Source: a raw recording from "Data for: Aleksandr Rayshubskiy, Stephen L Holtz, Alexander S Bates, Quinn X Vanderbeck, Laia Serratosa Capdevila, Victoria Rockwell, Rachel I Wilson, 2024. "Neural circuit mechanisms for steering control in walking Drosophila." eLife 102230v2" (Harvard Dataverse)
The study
The deposit holds 177 two-photon trials of the central complex in living Drosophila, inferred to be tethered on a ball, from four experimental and four control flies. Labels suggest GCaMP6f in E-PG compass neurons (60D05), with pump puffs (presumably ATP) meant to activate P-EN1 neurons through the P2X2 channel.

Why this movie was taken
It is one control trial, inferred to carry P2X2 without a P-EN1 driver. Top: green is inferred GCaMP6f, magenta the red detector (source unknown). Bottom: green dF/F of the same field, black-red-yellow-white for 0 to 1.0, against each pixel's 20th percentile. 250 frames, 0.2421 s each, cover 0 to 60.5 s. Inferred puffs: 3.2, 10.7, 20.7, 29.0, 36.6, 44.5, 51.8, 60.2 s; substance, dose and site unrecorded. Each frame averages 3 volumes of 16 planes (nominal 6 µm step), so depths overlap. Smoothed, no motion correction: brain movement can change dF/F. This recording is dim; scattered dF/F mottling is mostly noise. Neuropil unnamed (possibly ellipsoid body); scale and orientation unknown; walking not shown.

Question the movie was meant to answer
Without the P-EN1 driver, does the green signal change in level or position over the minute, and is any change related to the puff times?

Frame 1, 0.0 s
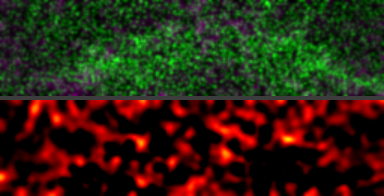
The E-PG neurons, inferred to carry GCaMP6f here, are the fly's compass cells. In other work, each samples a wedge of the ellipsoid body and projects to the protocerebral bridge. Recurrent excitation and broad inhibition confine their activity to one bump that tracks heading. P-EN1 neurons receive E-PG output in the bridge and return it to the ellipsoid body shifted by about one wedge, so when the fly turns, the side driven harder pushes the bump around.

The experiment presumably puffs ATP to open P2X2, a cation channel flies lack, and so force P-EN1 cells to fire and displace the bump. This fly probably has the channel transgene without the driver, so its P-EN1 cells should not respond. Any puff-locked change would point to leaky expression, ATP acting on its own, pressure moving the brain, or the fly's own turning.

Now, 3.2 s before the first inferred puff, the labelled neuropil holds a weak calcium signal in a broad, low arch, somewhat stronger along its two flanks. That arch mixes resting GCaMP fluorescence with activity and cannot identify the neuropil. The dF/F patches scatter equally inside and outside it, as noise would, so no compass bump can be resolved yet.

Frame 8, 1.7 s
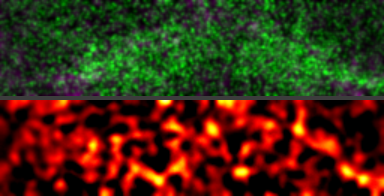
The E-PG population starts the recording a little dim and settles within two seconds, with no compass bump established before the first puff. The arch begins about 20% below its later level, regains most of that by 0.2 s and is level by 1.7 s. Both flanks rise together, unlike a bump, so an early shift in shared baseline calcium or in focal depth is likelier. The flanks stay stronger than the middle, probably because labelled neurites are dense there.

Most dF/F patches behave like noise. Two strong spots on one flank at 1.0 s are gone by 1.2 s, whereas a bump recruits neighbouring wedges together and GCaMP6f usually trails a calcium rise by a few hundred milliseconds.

One exception deserves watching: the thin tail beyond the opposite flank is about 15% brighter from 1.0 to 1.7 s, and by 1.7 s a broken streak follows the arch's outer edge. The tail does not measurably shift sideways across its own line, so brief activity in E-PG neurites is possible, though a change in depth could do the same. It precedes the inferred puff at 3.2 s, so the puff cannot have caused it.

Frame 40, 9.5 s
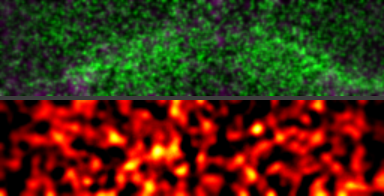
The E-PG population stays near its resting calcium level through the first inferred puff at 3.2 s, with no sustained response. By 4.4 s, about 1.2 s after the puff, the arch is neither clearly brighter nor displaced along its length, and its two flanks remain stronger than the middle through 9.5 s. Averaged over the two seconds after the puff, each flank and the crown stay within about 3% of their level before it. P2X2 strong enough to drive the E-PG cells through P-EN1 should probably exceed that. Its absence fits P-EN1 cells that lack the channel, but a weak or very brief response could be missed, and ATP delivery is unconfirmed.

The dF/F patches keep rearranging inside and outside the arch. A cluster within one flank at 9.5 s is not a wedge-sized rise that holds or travels, so without a resolvable bump, a heading shift cannot be tested. The tail noted at 1.7 s had returned to its usual brightness by 2.2 s, and the outer-edge streak had largely broken up by 2.9 s, so any E-PG activity there was brief and ended before the puff.

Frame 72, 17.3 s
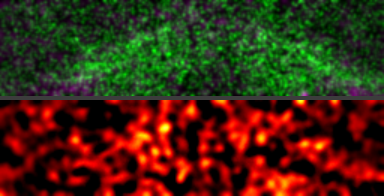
The E-PG population shows no resolvable response to the second inferred puff, at 10.7 s. Over the next 6.6 s the arch keeps its outline and its stronger flanks. One flank's dF/F patches join into a streak at 12.1 s, but this breaks up by 13.4 s. Strong spots then appear near the arch's crown at 14.6 s and within that flank at 16.0 s, both gone by the next sampled view. A turning fly could move its bump that far, but isolated spots do not establish a travelling bump. Two puffs without a sustained rise make strong leaky P2X2 drive less likely, if ATP reached the tissue.

A small spot at the field's lower edge, below the opposite flank, is bright in both detectors from 12.1 to 16.0 s. A calcium rise should mainly raise GCaMP6f, so slight brain movement or autofluorescent tissue is likelier. Whether the puff moved the brain is unclear, since dF/F there was already raised at 10.7 s.

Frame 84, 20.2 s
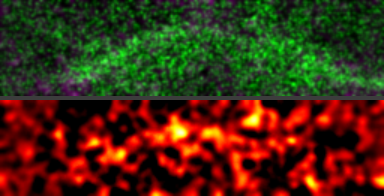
The E-PG population remains near its resting calcium level before the third inferred puff at 20.7 s, still without a resolvable compass bump. Two dF/F patterns are broader than the usual speckle. At 18.2 s a cluster brightens inside one flank, but it has broken up by 18.7 s. GCaMP6f can largely decay that fast, so a brief E-PG transient is possible, yet a moving bump should reappear in neighbouring wedges, and none takes over.

At 20.2 s raised patches line up from the other flank across the crown, where the raw signal also looks more continuous. E-PG neurites there may be more active, or a slight brain shift may have carried the arch's edge across dimmer pixels. Because it precedes the puff, this pattern belongs to the baseline. Only a rise that exceeds it and persists would suggest a puff response.

The lower-edge spot also flickers in both detectors until 19.7 s without a new puff, favouring ongoing small movement over puff pressure.

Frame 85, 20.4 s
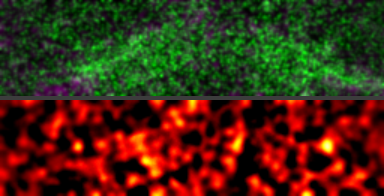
The E-PG population settles back to its mottled baseline just before the third inferred puff at 20.7 s, still with no resolvable compass bump. The raised patches that lined up across the crown at 20.2 s have broken up one frame later, and the raw GCaMP6f signal there is again weaker than in the flanks.

A calcium rise shared by many E-PG neurites should usually leave some GCaMP6f signal 0.24 s later, because the indicator takes a few hundred milliseconds to decay. Such abrupt loss makes the earlier suggestion of crown activity less likely and favours noise or a slight brain shift.

New dF/F spots, including a strong one at the outer edge of one flank and a loose cluster inside the other, are no larger than the usual flicker. The last view before the puff therefore gives no sign of a rise already under way, but shows how much the baseline changes without one.

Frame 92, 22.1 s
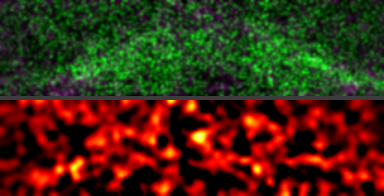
The E-PG population shows no sustained response in the first 1.4 s after the third inferred puff at 20.7 s, and its GCaMP6f arch keeps the same outline and stronger flanks. At 20.9 s, a broad cluster of raised dF/F spans the crown, which is when a fast response could begin. It has fragmented by 21.4 s, and a similar crown pattern came and went before the puff, so noise or slight brain movement remains likelier. A brief E-PG transient cannot be excluded.

The thin tail beyond one flank is more persistent, with small dF/F spots recurring from 20.9 to 21.9 s. Weak neurite activity is possible, but the tail behaved similarly at 1.0–1.7 s without a puff, and a narrow edge is sensitive to movement. By 22.1 s, a streak lies farther in along that flank, while an isolated spot appears near the crown; together they do not form a travelling bump. If ATP arrived, a third puff without a lasting rise again argues against strong leaky P2X2 drive.

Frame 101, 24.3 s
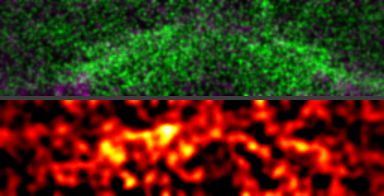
The E-PG neurites along one flank may now be showing their first wedge-scale calcium rise. From 22.1 to 23.6 s, dF/F stays at its mottled baseline. At 23.8 s, spots appear in mid-flank and near the crown, and by 24.3 s both have strengthened at nearly the same sites and joined along the flank's upper part, where the raw GCaMP6f edge is also clearer. The whole flank is then about 17% brighter than its recent level, while the other flank is only a few percent up. This growth in place is unlike the earlier spots, which mostly scattered, and would fit a compass bump strengthening as the fly moves or turns.

A weaker streak along the other flank's outer edge suggests brain movement, but the arch has not measurably shifted and the red detector does not rise with the flank. A slight tilt or depth change therefore remains the main alternative. The rise begins about 3 s after the third puff, following a flat interval, so direct P2X2 drive is an unlikely cause. If it is activity, it is probably spontaneous; persistence or travel into neighbouring wedges would strengthen that reading.

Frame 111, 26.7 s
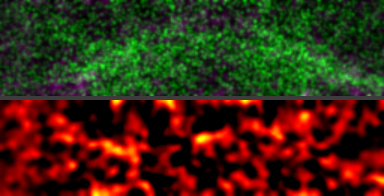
The possible calcium rise in the E-PG neurites along one flank does not hold. The joined patch lasts one more view, lying farther out toward the flank's foot at 24.5 s, and has broken up by 24.8 s. The flank's overall signal falls from about 17% above its recent level to near baseline by 25.2 s. That decline over somewhat under a second is slow enough for GCaMP6f, so a short E-PG transient remains possible, but the sustained, wedge-wide bump suggested at 24.3 s now looks unlikely.

Afterwards the flank's more prominent spots lie successively farther from the crown, ending as a streak in mid-flank at 26.7 s. A weak bump drifting as the fly turned could do this. However, the spots change shape, are no larger than the speckle elsewhere, almost fade into it at 26.2 s, and come without any rise in the flank as a whole, so chance alignment is likelier.

No puff falls in this interval. Any drift would therefore be spontaneous, and the fourth puff, at 29.0 s, must be judged against this unsettled baseline.

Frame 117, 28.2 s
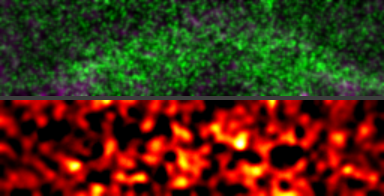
The E-PG population remains near its resting calcium level as the fourth inferred puff, at 29.0 s, approaches, and the possible drifting bump does not continue. The mid-flank streak of 26.7 s is gone by 27.0 s, replaced by a strong spot deeper inside the arch that is itself lost by 27.2 s. A bump moving through wedges should carry its activity into neighbouring neurites, so the earlier hint of drift was probably a chance alignment of spots.

Between 27.7 and 28.2 s, the stronger patches shift from that flank toward the crown and then to its far side, where a bright spot appears. A fast turn could move a bump this way, but the patches differ in shape and other spots appear alongside them, so this weak sequence deserves no more trust than the last. The raw GCaMP6f arch keeps its outline and stronger flanks. The raised crown dF/F at 28.2 s precedes the puff, so similar patches after 29.0 s would not by themselves indicate a response.

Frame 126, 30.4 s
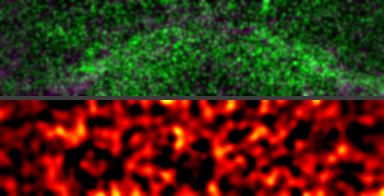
The E-PG population gives no sustained response in the first 1.4 s after the fourth inferred puff, at 29.0 s. The crown activity suggested at 28.2 s had already lost its brightest spot by 28.7 s, and at 29.2 s only short streaks cross the arch's interior.

The best candidate for a response comes at 29.6 s, when a compact, strong dF/F patch appears below the crown, in the dim region between the flanks, with slightly stronger raw GCaMP6f there. The timing would suit a fast puff-evoked or spontaneous E-PG transient. However, the patch has gone by 30.1 s without passing to neighbouring neurites, and no earlier puff produced a matching patch. Resting fluorescence is low there, so a few extra photons make a large ratio, and noise is likelier.

By 30.4 s the flanks still dominate an unchanged arch. If ATP arrived, a fourth puff without a lasting rise or shift again fits P-EN1 cells lacking P2X2, although a brief, weak response could be hidden.

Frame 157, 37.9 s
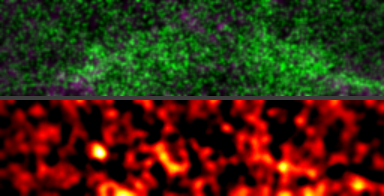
The E-PG population shows no sustained response in the first 1.3 s after the fifth inferred puff, at 36.6 s. From about 31 s the whole arch settles roughly 5% below its earlier level, between puffs. The red detector declines by a similar fraction over the same period, so bleaching or a slow depth change is likelier than falling calcium.

Raised dF/F near the crown at 32.8 s is replaced by 34.0 s with patches deeper in one flank. The arch's outer edges are crisp in the first view and softer in the second, and the arch shifts slightly, so brain movement is likelier than a travelling bump.

At 36.7 s a compact, strong spot appears below the crown, recalling the one at 29.6 s after the fourth puff. Repetition makes a brief puff effect worth checking, but this view barely allows time for one. The spot is gone by 37.9 s, and low resting fluorescence there exaggerates noise.

By 37.9 s dF/F is patchily raised in both flanks and low across much of the crown. Compass activity should favour one sector, so a small shift of the whole arch, or noise, fits better.

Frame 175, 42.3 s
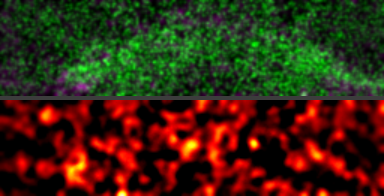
The E-PG population remains near its resting calcium level through 5.7 s after the fifth inferred puff, with no sustained rise or shift. The strongest candidate is a compact dF/F patch below the crown at 38.6 s, about 2 s after the puff, but it is gone by 39.4 s, when dF/F is low over most of the arch. Similar patches appeared about 0.6 s after the fourth puff and 0.1 s after the fifth. This variable delay weakens the possible puff link and suits noise in a dim region, though a brief E-PG transient cannot be excluded.

The arch's outer edges look crisp at 39.4–40.1 s and softer by 42.3 s, when the foot of one flank brightens and the opposite tail becomes more diffuse. Slight brain movement or a depth change explains these paired changes better than a compass bump, which should favour one sector and persist. The unsettled baseline precedes the sixth puff at 44.5 s.

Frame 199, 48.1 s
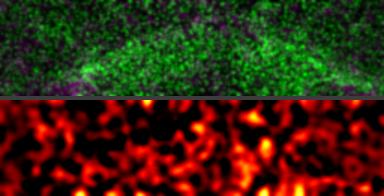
The E-PG population shows no sustained response through 3.6 s after the sixth inferred puff, at 44.5 s. The arch keeps its outline and its dim centre, and 0.7 s after the puff dF/F is only patchily raised, mostly in one flank and near the crown.

The strongest candidate comes at 47.1 s, about 2.6 s after the puff, when several strong dF/F patches gather across the middle of the arch. They cover more tissue than the single spots seen below the crown after the fourth and fifth puffs, so a brief E-PG transient deserves consideration. Yet the raw GCaMP6f signal there is not clearly stronger, and the cluster has largely gone by 48.1 s, when patches stand out on the crown's far side and inside that flank. A turning fly could move its bump this way, but views a second apart cannot establish travel, and noise in dim tissue remains likelier. Without a consistent delay or lasting rise, the sixth puff adds little evidence for leaky P2X2 drive.

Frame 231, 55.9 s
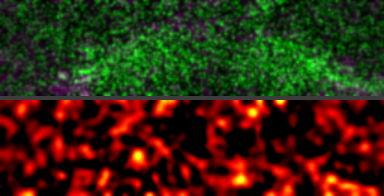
The E-PG neurites from the crown down one whole flank now show the trial's strongest candidate for compass activity. From 48.6 to 49.6 s, five consecutive views, that flank is about 15–25% brighter than in the preceding seconds, and the crown also rises, filling the usual gap at 49.3 s. The other flank and the red detector do not rise, and the arch hardly shifts. A one-sided rise lasting about a second is what a compass bump strengthening as the fly moved would produce, and it stands well clear of the noise. As it fades, dim tissue above the other flank brightens at 49.6–50.1 s, and by 50.5 s the crown is about a fifth below its earlier level, so a tilt or depth change remains possible. The rise starts about 4 s after the sixth puff and ends before the seventh, making a direct puff effect unlikely.

After the seventh puff, at 51.8 s, dF/F is only speckled at 52.0 s, and the flanks and crown stay within about 6% of their previous level. Patches gather in the same flank at 53.2 s, then along the lower arch in both flanks at 54.7 s, and a streak follows the thin tail beyond that flank by 55.4 s. The whole arch slides slightly toward its base between about 53 and 54.5 s, so movement explains the two-sided pattern better than a travelling bump. No sustained response follows, as expected without P-EN1 drive, if ATP arrived.

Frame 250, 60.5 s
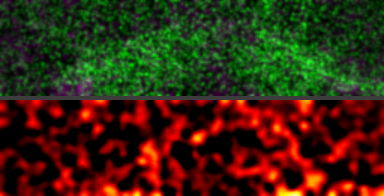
The brain's slow movement, more than E-PG activity, now shapes the dF/F in the thin tail beyond one flank. A streak recurs there through 59.8 s, strongest at 57.3 and 59.0 s, weaker and broken at 58.3 s, and by 60.5 s only spots remain. Sustained local activity, even one edge of a compass bump, could look like this. However, the tail lies lower than it did before the seventh puff, so it covers formerly dim tissue along its lower border, where dF/F is exaggerated. When the slide is allowed for, the tail itself is less than about 10% brighter than before, which leaves little room for a strong calcium rise.

Both flanks stay near their recent level, and the patches along the lower arch again fit the slide. The streak began about 3.6 s after the seventh puff, and the eighth, at 60.2 s, cannot be judged 0.3 s later. Across the minute, the E-PG population shows no reproducible puff-locked rise or shift, consistent with P-EN1 cells lacking P2X2, although ATP delivery is unconfirmed and weak responses could be hidden.

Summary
E-PG neurons encode heading as one bump of activity, held in place by recurrent excitation and broad inhibition. P-EN1 neurons feed that activity back shifted, so turning moves the bump (PMC5440168). P2X2 should let ATP drive P-EN1 cells, but this control presumably lacks the driver. The labelled neurites, inferred to be E-PG, kept a weak GCaMP6f arch with stronger flanks over a dim centre from 0.0 to 60.5 s, probably the upper part of the ellipsoid body ring. That stable pattern probably reflects neurite density. The one clear departure came at 48.6–49.6 s, when the crown and one whole flank brightened by about 15–25% while the other flank and the red detector did not. A smaller rise along the other flank at 24.3 s, about 17%, faded within a second. Both could be short E-PG transients, though depth changes are not excluded. Most other dF/F patches behaved like noise, and the tail streak at 55.4–59.8 s came mainly from the brain sliding.

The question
The movie answers this partly. The GCaMP6f signal fluctuated, but showed no reproducible change in level or position tied to the puffs. After the first seven puffs, the two-second level of each flank averaged within about 3% of that before, no more than at random times; a consistent 10% rise would have stood out. The brain drifted slowly but did not shift consistently at the puffs. From about 31 s the arch was roughly 5% dimmer, and the red detector fell similarly, so bleaching or depth is likelier than calcium. The 48.6 s rise came about 4 s after the sixth puff and was not repeated. The eighth puff, at 60.2 s, came too late to judge. This argues against strong leaky P2X2 drive only if ATP arrived. Without a lasting bump, a heading shift could not be tested.

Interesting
1. E-PG neurites from the crown down one flank brightened together for about a second from 48.6 s. It could be a bump strengthening as the fly moved. Confidence is moderate that the brightening is real and lower that it is calcium, because dim tissue above the other flank brightened as it ended. Separate imaging planes and walking data would test it.

2. The thin tail raised its dF/F twice for probably different reasons. At 1.0–1.7 s it brightened about 15% without shifting across its line, so brief neurite activity is possible. At 55.4–59.8 s it had moved onto dimmer tissue, and little rise remains once that is allowed for. A calcium-insensitive reporter in the same neurons should brighten only if movement or depth is responsible.

3. No lasting compass bump was resolved, although E-PG activity can track heading even in darkness (PMC5440168) and moving bumps were plain in other control flies of this deposit, including an equally dim-scaled one. A bump of that strength should have been visible here, so weak expression, a depth that missed it, or an inactive fly are the likely reasons. Rotating a visual landmark while imaging single planes with more signal should reveal a bump that follows it.

